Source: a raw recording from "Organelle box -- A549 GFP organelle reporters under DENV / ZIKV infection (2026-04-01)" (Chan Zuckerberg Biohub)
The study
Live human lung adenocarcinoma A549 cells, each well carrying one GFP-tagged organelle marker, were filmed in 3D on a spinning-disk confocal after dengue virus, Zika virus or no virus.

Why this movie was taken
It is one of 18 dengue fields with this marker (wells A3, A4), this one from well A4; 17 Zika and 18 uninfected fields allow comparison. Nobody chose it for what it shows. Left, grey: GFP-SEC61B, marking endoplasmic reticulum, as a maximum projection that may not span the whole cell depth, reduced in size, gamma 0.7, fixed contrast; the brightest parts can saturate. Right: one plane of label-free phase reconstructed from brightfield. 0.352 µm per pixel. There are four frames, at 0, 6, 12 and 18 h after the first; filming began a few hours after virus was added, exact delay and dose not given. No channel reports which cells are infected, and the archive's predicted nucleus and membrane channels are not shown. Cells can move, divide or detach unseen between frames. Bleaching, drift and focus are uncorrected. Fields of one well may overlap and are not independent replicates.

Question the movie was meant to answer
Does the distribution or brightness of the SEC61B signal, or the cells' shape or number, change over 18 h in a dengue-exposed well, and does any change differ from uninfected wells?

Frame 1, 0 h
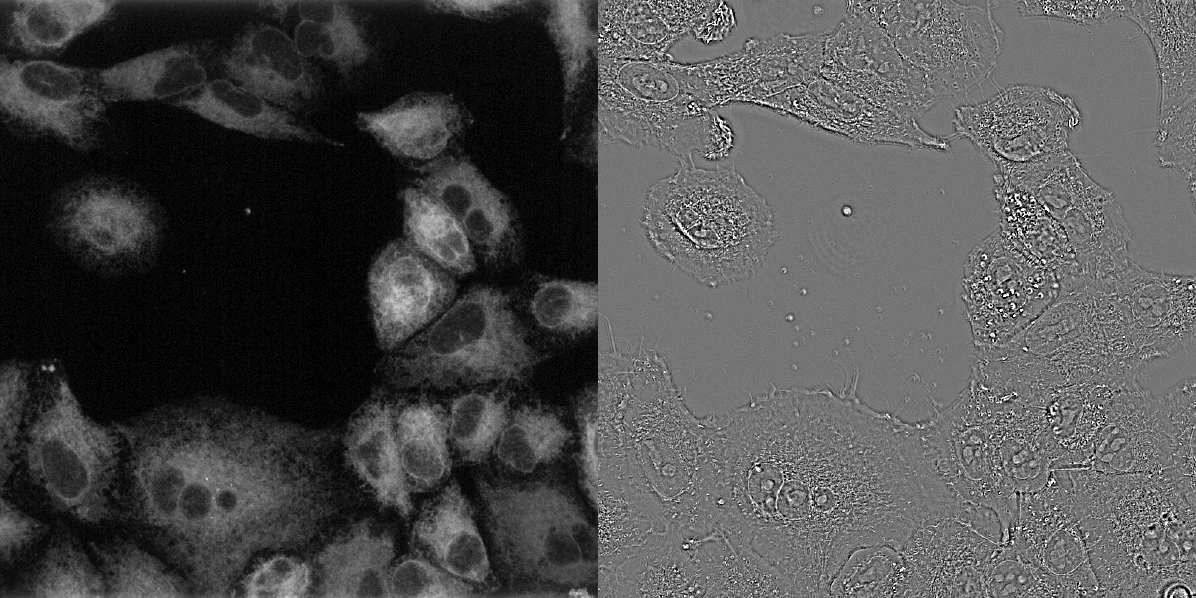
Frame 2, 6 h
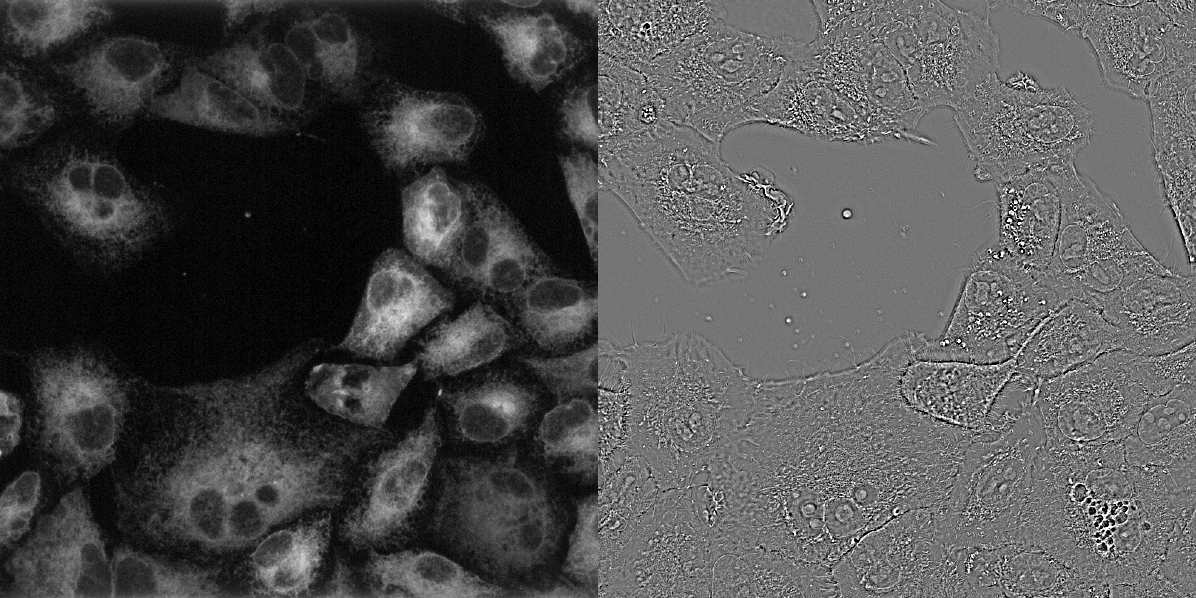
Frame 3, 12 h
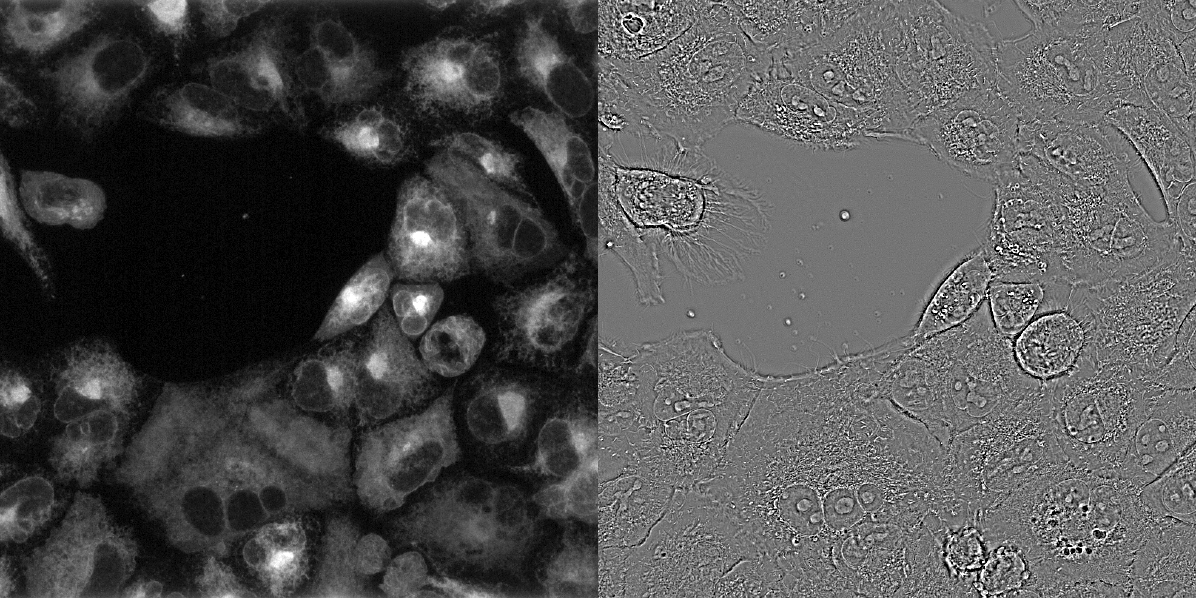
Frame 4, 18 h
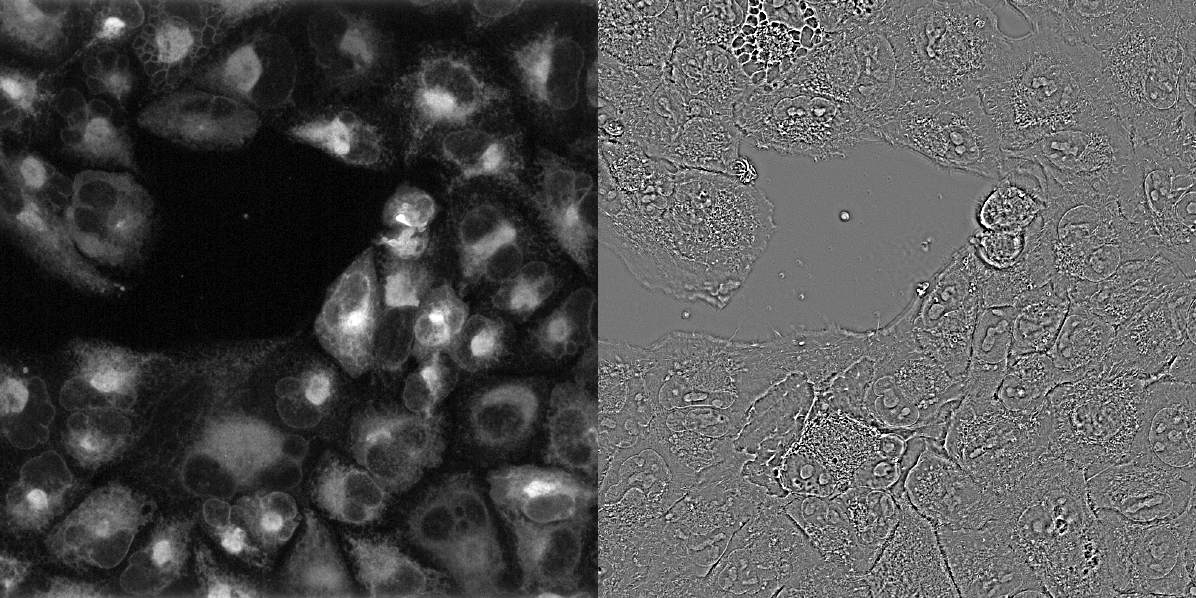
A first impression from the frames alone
SEC61B gathers into typically one dominant juxtanuclear ER mass per cell, in many cells within one 6 h interval. The frames show mostly ordinary reticular ER at 6 h, then compact dense masses in many separate cells at 12 h that are larger and more common at 18 h. The notes measured 2, 10 and 14% of ER signal in patches at 6, 12 and 18 h, against no more than about 2% in two uninfected fields, with total signal nearly flat. This points to redistribution of existing membrane or marker, not a general gain. Typically one mass per cell, beside a still visible nuclear rim, suggests a single collecting site. Known work describes flavivirus perinuclear ER compartments. That infection drives this in these cells is inference, because no marker reports infection and few control fields were compared.

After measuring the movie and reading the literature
Dengue-exposed cells pile up ER beside nucleus
In a well given dengue virus, 33 of 46 cells had gathered endoplasmic reticulum, the cell's internal membrane network, into one dense clump beside the nucleus by 18 hours of filming, against 7 of 79 cells in two uninfected wells, an effect already described for dengue and Zika viruses.

No test here shows which cells are infected or what the masses contain; that would need viral staining and an untagged ER protein, and neither is available. What follows is an association between dengue-exposed wells and a shape.

At 0 h the SEC61B-labelled endoplasmic reticulum is an ordinary lacy network, denser near the nucleus. By 12 h many cells hold a compact, bright body in the hollow of the nucleus. At 18 h, 33 of 46 marked cells have one such mass; in the second dengue well, 37 of 63 do; in two uninfected wells, 7 of 79. Marking was not blinded, but the mass test was automatic and its ordering holds at four contrast cuts.

The masses number 1, 4, 26 and 35 at the four times. At 6 h this is no more than in controls, so the change appears between 6 and 12 h, later than the first reader's start frame. In the second dengue well the count slips from 43 to 37 at the end. A Zika field reaches 27, late. Three uninfected fields end at 1 to 5, but two overlap, leaving two separate control areas.

Is membrane moved rather than made? Mean signal over cell area is flat. The dimmest 90% of cell pixels lose 8% here and 6% in the second dengue well, against -1 to +7% in controls. This fits redistribution, but modestly. Balanced synthesis, marker sorting, or a change in cell thickness seen through the maximum projection could contribute. Projection alone is unlikely to explain the masses, because controls are projected alike and the masses are sharp-edged in flat cells.

The best explanation is the perinuclear flavivirus replication compartment, by inference from published matches. The nearest paper describes ER condensing into a single compartment beside a bean-shaped nucleus after Zika, with similar structures for dengue serotype 2. Another images bright perinuclear ER aggregates of 50-300 µm² live, with viral proteins and double-stranded RNA, rising from 16 h. A third shows perinuclear ER signal rising in live dengue-infected cells along with an infection reporter. Stacking promoted by the GFP tag could add to the sharp edges, but the marker alone rarely gives masses. Controls hold a mild ER-dense zone in the same place, so the site is probably the cell's normal ER centre.

What is left as new is only the cell line and marker. The observation is real and strong in the fields counted, but the effect is known, so it scores low.

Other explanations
1. Organized smooth ER (stacked membrane made by weakly sticky GFP on a tail-anchored ER protein), triggered or enhanced by infection. For: compact, sharp-edged bodies. Against: uninfected cells with the same marker rarely show any (7 of 79). Untested without an untagged ER protein; may contribute. About 0.08 as the main cause.
2. ER stress or inoculum toxicity without replication. For: some cells round up; no infection readout excludes it. Against: delayed onset, in spread cells with intact nuclear rims. About 0.04.
3. Ordinary centrosomal polarity of ER, or crowding. For: controls have a diffuse denser ER zone in the same place and a few pass the strict test. Against: controls also grow more crowded, yet median patch contrast at 18 h is 1.60-1.67 versus 2.57. About 0.02 for the whole effect, though it probably sets the site.
4. Projection, focus, saturation, display. A maximum projection brightens thick or rounded regions and may miss depth, so it could enlarge masses and mimic depletion at thin edges; a change in cell height cannot be excluded. Against: controls are projected the same way, and masses are sharp-edged beside sharp nuclear rims in flat cells. About 0.01 for the whole effect.

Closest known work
PMC8699624 (passages read), nearest in appearance. Same: ER condenses into a single large compartment beside a nucleus bent into a bean shape, for Zika, with similar compartments for dengue serotype 2. Zika: 23% of infected cells at 12 h, 79% at 24 h. Differs: SNB19 cells, mostly fixed and stained; toroids typical; dengue slower than Zika, whereas here the one Zika field opened lags (dose unknown).

PMC10754076 (results read in part), nearest in method. Same: live imaging of an ER membrane marker; large bright perinuclear aggregates of 50-300 µm², holding 51% of cell ER versus 27% in the equivalent control region; rising from 16 h after infection; stated to hold for dengue (its Fig S2, not seen). Differs: HeLa cells, another marker, viral staining, fine time steps showing many small clusters merging.

PMC9640912 (passages read). Same: live dengue-infected cells show rising perinuclear ER signal over about 20 h, absent in mock, correlated with an infection reporter. Differs: protease-cleaved reporter, read as expansion.

PMC8430881, PMC7804115 (organized smooth ER): search openings only, not opened.

Left as new: only the A549/SEC61B setting.

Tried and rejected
Claim of precursors at 6 h: dropped, not above controls. Claim that a fifth of outside signal is lost: replaced by a mass-blind measure giving 6-8%. Smooth texture as a mark of masses: same in control patches. Local phase texture: no difference at masses (41.9 vs 45.2). Patch cuts at 2x and 2.5x: also flag ordinary control ER zones, up to 21.5% and 8.8%. Gini index: weak separation. Giant-cell radial profile: core-to-edge 1.79, 3.12, 1.49, 3.62, confused by overlying neighbours at 12 h. Viewing folders other3 and other6 failed.

